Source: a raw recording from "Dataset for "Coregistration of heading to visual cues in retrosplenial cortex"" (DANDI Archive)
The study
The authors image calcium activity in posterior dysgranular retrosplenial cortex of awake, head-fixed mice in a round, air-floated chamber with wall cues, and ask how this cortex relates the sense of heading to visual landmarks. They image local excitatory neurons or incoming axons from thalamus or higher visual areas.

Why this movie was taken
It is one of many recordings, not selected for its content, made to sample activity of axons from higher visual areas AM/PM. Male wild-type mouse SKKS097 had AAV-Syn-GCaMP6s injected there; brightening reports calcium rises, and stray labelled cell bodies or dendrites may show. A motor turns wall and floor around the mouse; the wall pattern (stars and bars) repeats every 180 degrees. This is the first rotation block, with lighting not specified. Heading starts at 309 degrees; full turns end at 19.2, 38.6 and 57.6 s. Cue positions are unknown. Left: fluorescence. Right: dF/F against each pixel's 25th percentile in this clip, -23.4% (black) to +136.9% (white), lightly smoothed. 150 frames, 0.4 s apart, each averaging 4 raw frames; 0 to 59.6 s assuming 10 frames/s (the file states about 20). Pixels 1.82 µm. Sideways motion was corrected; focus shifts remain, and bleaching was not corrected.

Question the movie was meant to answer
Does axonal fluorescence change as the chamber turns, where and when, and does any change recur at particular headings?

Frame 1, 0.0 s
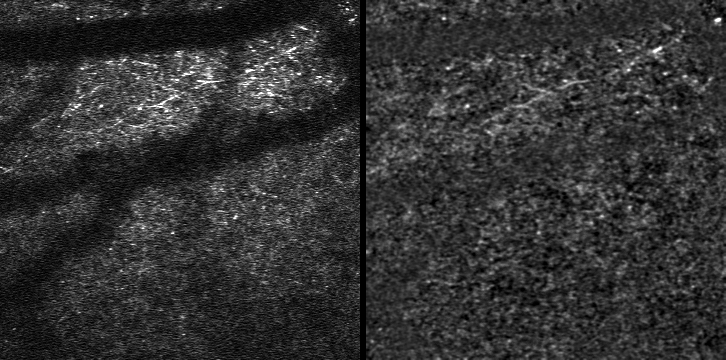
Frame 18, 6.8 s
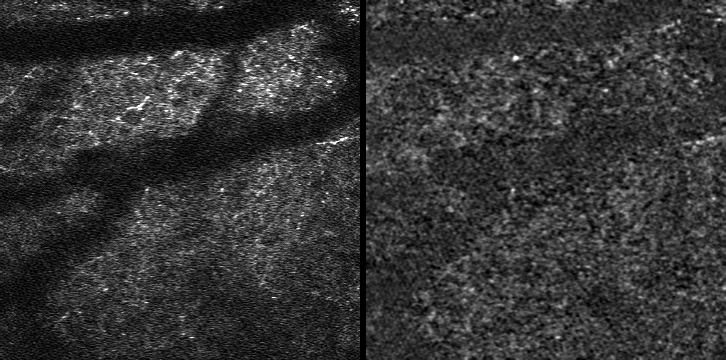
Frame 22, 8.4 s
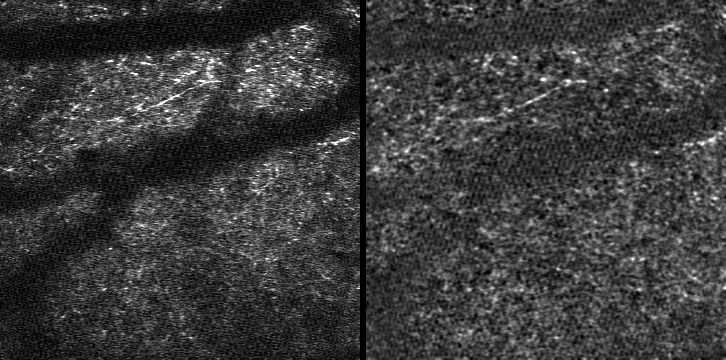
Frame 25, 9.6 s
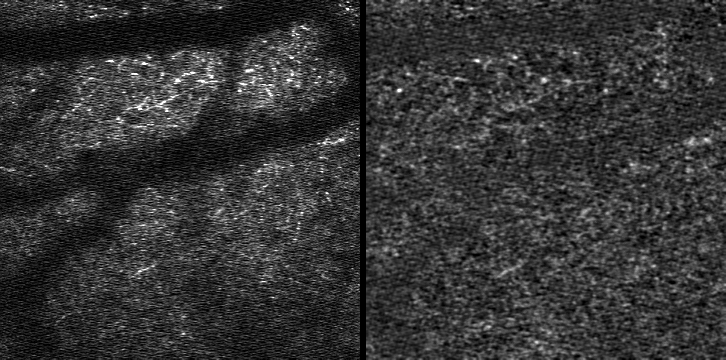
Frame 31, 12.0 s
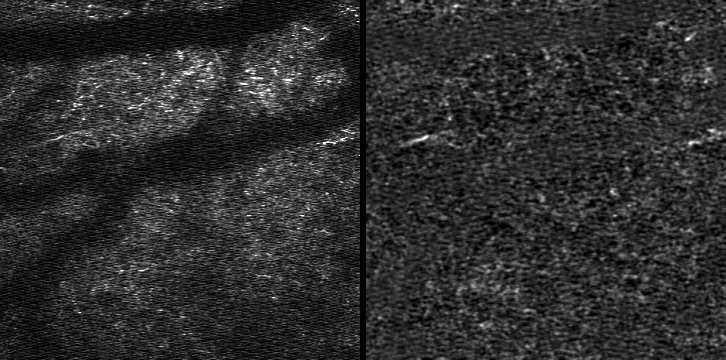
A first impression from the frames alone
One axon-like process brightens at every half turn, once per repeat of the wall pattern. The process is already raised at 0.0 s, then rises at 8.4, 18.0 (weak), 27.6, 36.0, 46.8 and 56.0 s along the same course, with quick rises and slower falls. GCaMP6s after a spike train behaves this way. An input repeating twice per turn would suit a neuron driven by the visual pattern rather than by true heading. Brain movement evoked by the pattern could also bring this fibre into focus on the same schedule, and the narrow vessel shadow faded at 27.6 s and about 47 s.

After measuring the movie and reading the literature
Visual fibre lights up twice per chamber turn
In one minute of recording, a nerve fibre in the mouse's retrosplenial cortex brightened at six of six half turns of a chamber whose wall pattern repeats every half turn, and many of its neighbours kept the same rhythm, as the source paper already reports for fibres from visual areas.

What could not be tested comes first: darkness, gaze, a calcium-insensitive marker, a z-stack, and the wall turning without the floor were not available. That this process is visually driven is therefore inferred; that it brightens once per half turn is seen.

The process between the two large vessels rose at six of six half turns, peaking at 8.8, 18.0, 28, 36.4, 47 and 56.4 s. Five of the six rises begin at 96-103 degrees modulo 180; the fourth is about 25 degrees early. Drawing the path from a single event leaves the other rises unchanged, so choosing the path at known peaks did not create the rhythm. Two cycles per turn explain 49% of its variance, above every one of 3000 noise surrogates. Two smaller bumps fall off the rhythm.

Focus is the serious rival. One event, at 27-27.6 s, coincides with a large whole-field change, and two others with moderate ones. Vessel-based depth proxies covary with the process, and removing six of them lowers its amplitude by a third, leaving R2 0.35. Removing five components of the rest of the field abolishes the rhythm, but those components carry the rhythm of other fibres. Sharpness measures carry no half-turn rhythm although they detect an injected blur. A partial focus contribution remains possible.

What speaks most against focus is the rest of the field. Of 323 small objects chosen for this rhythm in the first half of the clip, 260 kept their own phase in the second half; the selection found none at 2.5 or 3 cycles per turn. Their phases are uneven but span the whole half turn, where one focus movement would mainly give two opposite groups. The three other symmetric-wall movies agree, so four of four movies, but only two mice. Movies from a third mouse show little of it but are weak controls.

Processing is unlikely to have made the rhythm. Averaging four raw frames only smooths within 0.4 s, and sideways registration left shifts with almost no half-turn rhythm. My traces use the fluorescence panel, not dF/F. The excerpt is one minute, three turns, and cannot show whether the response lasts through the block.

The best reading is a visually driven AM/PM axon. The source paper made the test missing here: with paired symmetric cues, AM/PM axons had two peaks about 180 degrees apart in light and lost their tuning in light-off, plotted according to its caption in Fig. 4E. The record names this session as dual-cue visual-axon imaging. This is a clean single example of the paper's own result; the unequal halves and the early fourth response are too few to claim more.

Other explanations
1. Focus shift timed to rotation as the main cause: about 7%; a partial contribution to peak heights is not excluded.
For: frames 68-70 (27-27.6 s) are among the largest whole-field changes (97-99th percentile), so 1 of 6 events is confounded; change is also raised at frames 21 (87th) and 141-142 (84-92nd). Six depth proxies with squares remove 40% of the trace variance and cut the 2-cycle amplitude from 19.6 to 12.8. Vessel-edge and big-vessel proxies correlate 0.42 and -0.44 with the process, with 2-cycle R2 0.18 and 0.12. A bright neighbour is near antiphase (R2 0.43, r -0.59). Phases in this movie cluster in part.
Against: R2 stays 0.35 after the regression; two sharpness proxies have 2-cycle R2 0.01-0.02, while an injected 0.6-px 2-cycle blur gives 0.30-0.39. That control is only a stand-in for axial motion, and the vessel proxies did not detect the injected blur, so they are not validated. The narrow-vessel ratio is up at 46.8-47.6 s (z 0.7 to 1.6), mildly at 27.6-28 s (0.4 to 0.8), but down at 8.4-8.8, 18.0 and 56 s.
2. Floor texture, paw steps, arousal or wobble twice per turn: about 7%. Wall and floor turn together; phase diversity argues against one global signal. The paper's loss of AM/PM axon tuning in light-off argues against it for the pathway, not for this fibre.
3. True heading: one peak per turn expected; 1-cycle R2 0.03. Under 1% as the main signal.
4. Chance: rejected.

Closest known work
Nearest: PMC10082791 (passages opened). Same pathway, set-up, wall and result; it adds the light-off test. Nothing is left as new beyond one worked example.
PMC9761682 (passages opened): twofold and fourfold directional tuning of rat retrosplenial neurons in symmetric environments; cell firing in freely moving rats, persists in the dark, so a different signal.
PMC7438634 (passages opened): mouse retrosplenial cell bodies tuned to stimulus position with retinotopy, which fits fibres with different phases; gratings, not axons in a turning chamber.
PMC7318612 (abstract only): axial motion artefacts in synaptic imaging.

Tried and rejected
Regressing out principal components of the rest of the field removes the rhythm (R2 0.29 at 3 components, 0.00 at 5). Taken alone this goes against my reading, and it is the reader's refutation test in a crude form. It is not specific to depth: components 3 and 4 carry the half-turn rhythm (R2 0.81, 0.74) in a field full of rhythmic objects. The proper z-stack regression could not be run.
Control paths near the process gave high or inverted 2-cycle values, probably where core or flanks overlapped it; distant paths gave R2 0.00-0.21.
The circular path choice was tested and made no difference.
My first statement that the SKKS103 movies show no once-per-turn signal was too strong: one decodes it weakly (50, chance 90; 66 at 2 cycles).
Searches found no closer paper.

